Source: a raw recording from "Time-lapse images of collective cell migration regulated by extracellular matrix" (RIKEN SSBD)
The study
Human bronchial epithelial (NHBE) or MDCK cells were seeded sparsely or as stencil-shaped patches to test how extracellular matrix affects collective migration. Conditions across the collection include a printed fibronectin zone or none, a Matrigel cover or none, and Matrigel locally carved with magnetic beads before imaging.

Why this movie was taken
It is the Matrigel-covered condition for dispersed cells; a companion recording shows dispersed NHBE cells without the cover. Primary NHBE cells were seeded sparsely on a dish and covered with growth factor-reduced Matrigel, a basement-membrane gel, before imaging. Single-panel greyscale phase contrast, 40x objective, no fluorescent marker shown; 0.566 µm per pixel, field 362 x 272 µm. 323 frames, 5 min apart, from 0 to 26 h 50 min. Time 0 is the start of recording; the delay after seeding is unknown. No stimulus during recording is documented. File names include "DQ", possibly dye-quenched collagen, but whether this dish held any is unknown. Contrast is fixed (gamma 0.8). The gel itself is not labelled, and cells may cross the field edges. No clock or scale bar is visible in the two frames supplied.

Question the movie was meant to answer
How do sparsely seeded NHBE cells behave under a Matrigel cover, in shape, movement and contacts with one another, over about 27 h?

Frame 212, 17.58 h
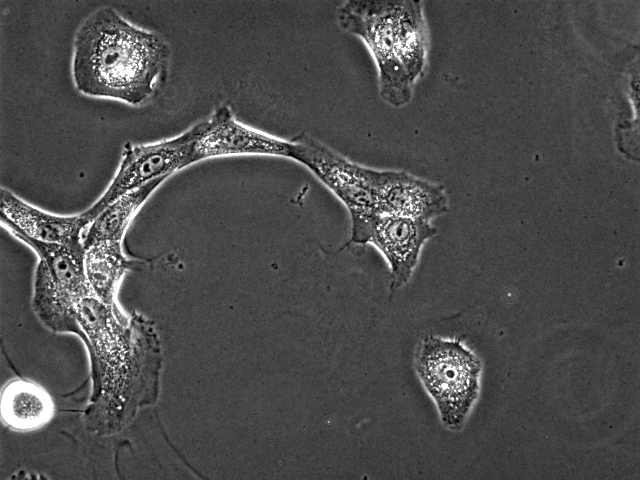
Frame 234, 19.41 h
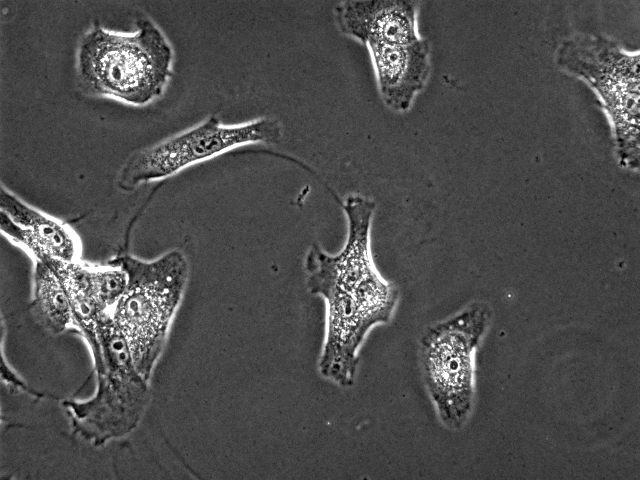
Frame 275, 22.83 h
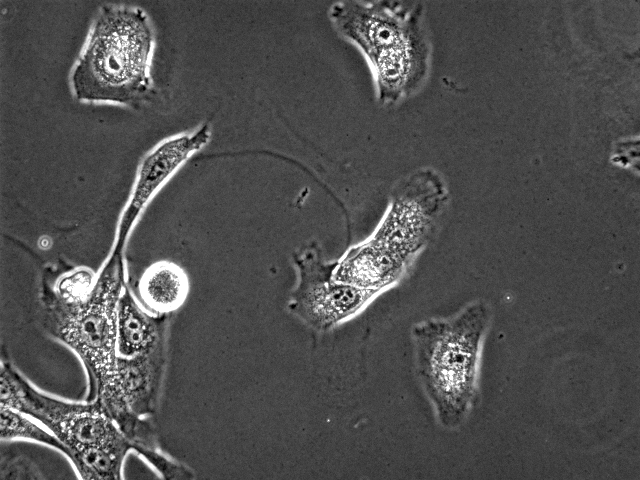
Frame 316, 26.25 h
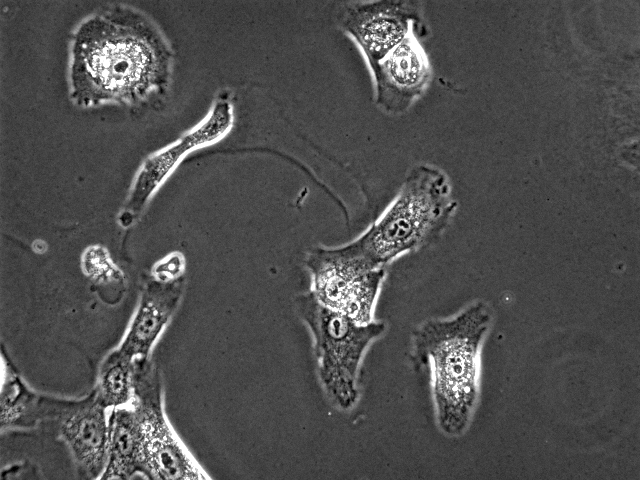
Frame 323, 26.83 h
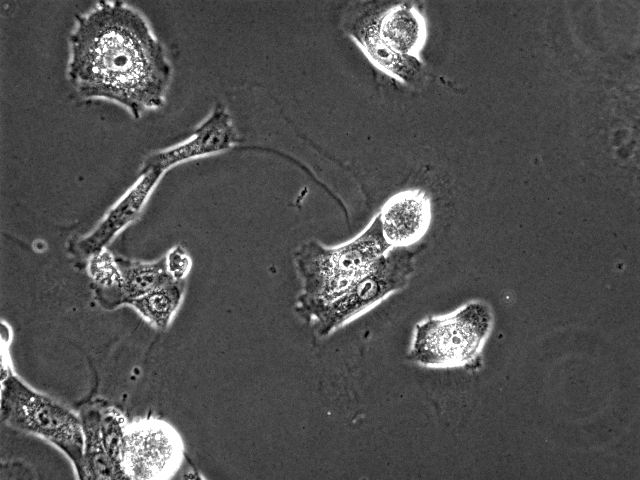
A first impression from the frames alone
The empty arch leaves two walls, a strong inner line and a fainter outer outline that includes the crown's pointed apex. Seen: from 19.91 h faint outer lines appear outside the strong concave line. By 23.75 h they outline an angular crown, resembling the place where the crown cell's convex lamella used to stand. A single retraction fibre or one taut crease would not reproduce both edges of the strand. Inference: the gel may hold a cast of the strand, roughly a cell width wide, with the smooth inner wall more strongly imprinted than the side that repeatedly protruded. Edge deposits of matrix or membrane could give a similar double outline. The notes mention only a parallel line on the right limb.

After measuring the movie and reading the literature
Passing cells redraw both edges of tracks
Under a Matrigel cover, one emptied cell track shows two edges about a cell width apart; the outer edge appeared or darkened after three passages of single compact cells and faded over hours, so most of it is not a stored print of the earlier multicellular strand, although not every passing cell left such an edge.

Bronchial epithelial cells under Matrigel repeatedly travel around one arch. When it empties late in the movie, two edges remain: a strong inner curve and fainter outer lines about 16 µm away on the limbs. The observation is correct. The lines are visible in single frames and far above background (-10 to -21 grey levels; null -0.5 +/- 1.0), so neither averaging nor drift correction made them.

The reader suggested that they preserve the strand that stood there at 14-18.5 h. Timing argues against this as the main cause. After the strand left the right limb, the outer line was a weak trace, about -3, while the inner line was plain. One cell then passed, and the outer line measured -13 to -15. The apex stayed near noise for about three hours, until a blebbing cell occupied it in frames 278-281; a cap at -10 to -13 remained when it left. The angular crown at 23.75 h was thus about 20 minutes old.

Counting every scored vacancy at these places, a strong line followed 5 of 8 left by a single-cell-sized occupant and 2 of 17 left by a larger mask; in those two a single cell was last to leave. All seven come from three late passages, so they are not independent. Three single-cell vacancies left nothing there, including the apex after the very cell that wrote both limbs, and bright cells at frames 43-48 and 97-100 left mainly the inner line. Being compact is therefore not sufficient. Twice early on, a compact cell backing out of the left limb left a closed U-shaped outline of about its own width, so paired edges are not confined to the late crown.

The outer lines fade with half-lives of 2.5-3.7 h, the inner with about 5 h. A redrawn right line lies 0.9 µm from its predecessor. The strand may still have set the corridor.

The nearest paper is the source itself, which reports tracks, followers and a confocal tunnel with deposited fibronectin. Dense edges of cell-made channels and long-lived footprints are known elsewhere. What is left as new is the time course of the outer margin in one arch.

The cause is untested. Phase contrast cannot separate compressed gel from fibronectin or membrane, nor show an empty lumen; brightness between and outside the walls is equal. The uncovered movie shows no such free pairs by eye, but the automated comparison was inconclusive. Live imaging of labelled laminin during single-cell passages would decide.

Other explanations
1. Cast of the whole 14-18.5 h strand (0.15 as main cause). For: the weak -3 trace before the first late passage; the strand's outer edge ranged across the later lines, best single frames 2.0-2.4 px away. The strand may have set the corridor. Against: right outer contrast rose about fourfold only after a passage, and the apex line was at noise for about 3 h before a cell revisited it.
2. Retraction fibres, membrane or fibronectin left along cell edges (0.3, may coexist). For: lines join cell rears, fibronectin lies in the tunnel, and not every passage leaves a line. Against a taut fibre: persistent curvature, closed cap and closed U ends. A deposit is not excluded.
3. Focus, drift, display or averaging (<0.03): lines are in single frames, local, and change with passages.

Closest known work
Nearest: PMC8239002 (opened, source paper): same movie; track, tunnel, following cells, fibronectin. Left as new: the time course of the two margins, and that the outer one is rewritten late.
PMC6175826 (opened, passages): MDA-MB-231 cells in plastic basement-membrane/alginate gels open lasting channels with matrix densified along the edges. Same idea of dense edges; differs in cell, gel and persistence.
PMC8257581 (opened, passages): MDCK cells leave long-lived fibronectin/laminin footprints that guide later movement. Same path reuse; differs in 2D printed surfaces without overlay.
PMC10431708 (abstract only): fibroblast membranous tracks guide cancer cells; relevant to the deposit rival.

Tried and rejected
A general rule that compact cells write the outer wall and flat or strand cells do not: narrowed, because 3 of 8 single-cell vacancies left no line and bright cells at 43-48 and 97-100 left mainly the inner one. My occupant classes use mask area, which merges touching cells, so 2 of 17 large-mask events were last left by a single cell. Search for a displaced outer line in a check often stopped at its inner limit (-13 to -14 px), so those 'darkest' values are not used.
Distance from lines to strand outlines discriminates poorly: halos offset masks and the strand edge wanders. Threshold cell widths (mostly 21-30 µm) include the halo, so wall-to-wall fit is by eye only. Line density in covered vs uncovered movie: the first run seemed to differ (14.1 vs 4.0), the stricter one did not (5.3 vs 4.7); neither is used. A check returned nothing. The first inner-line control had no overlap and was redone.

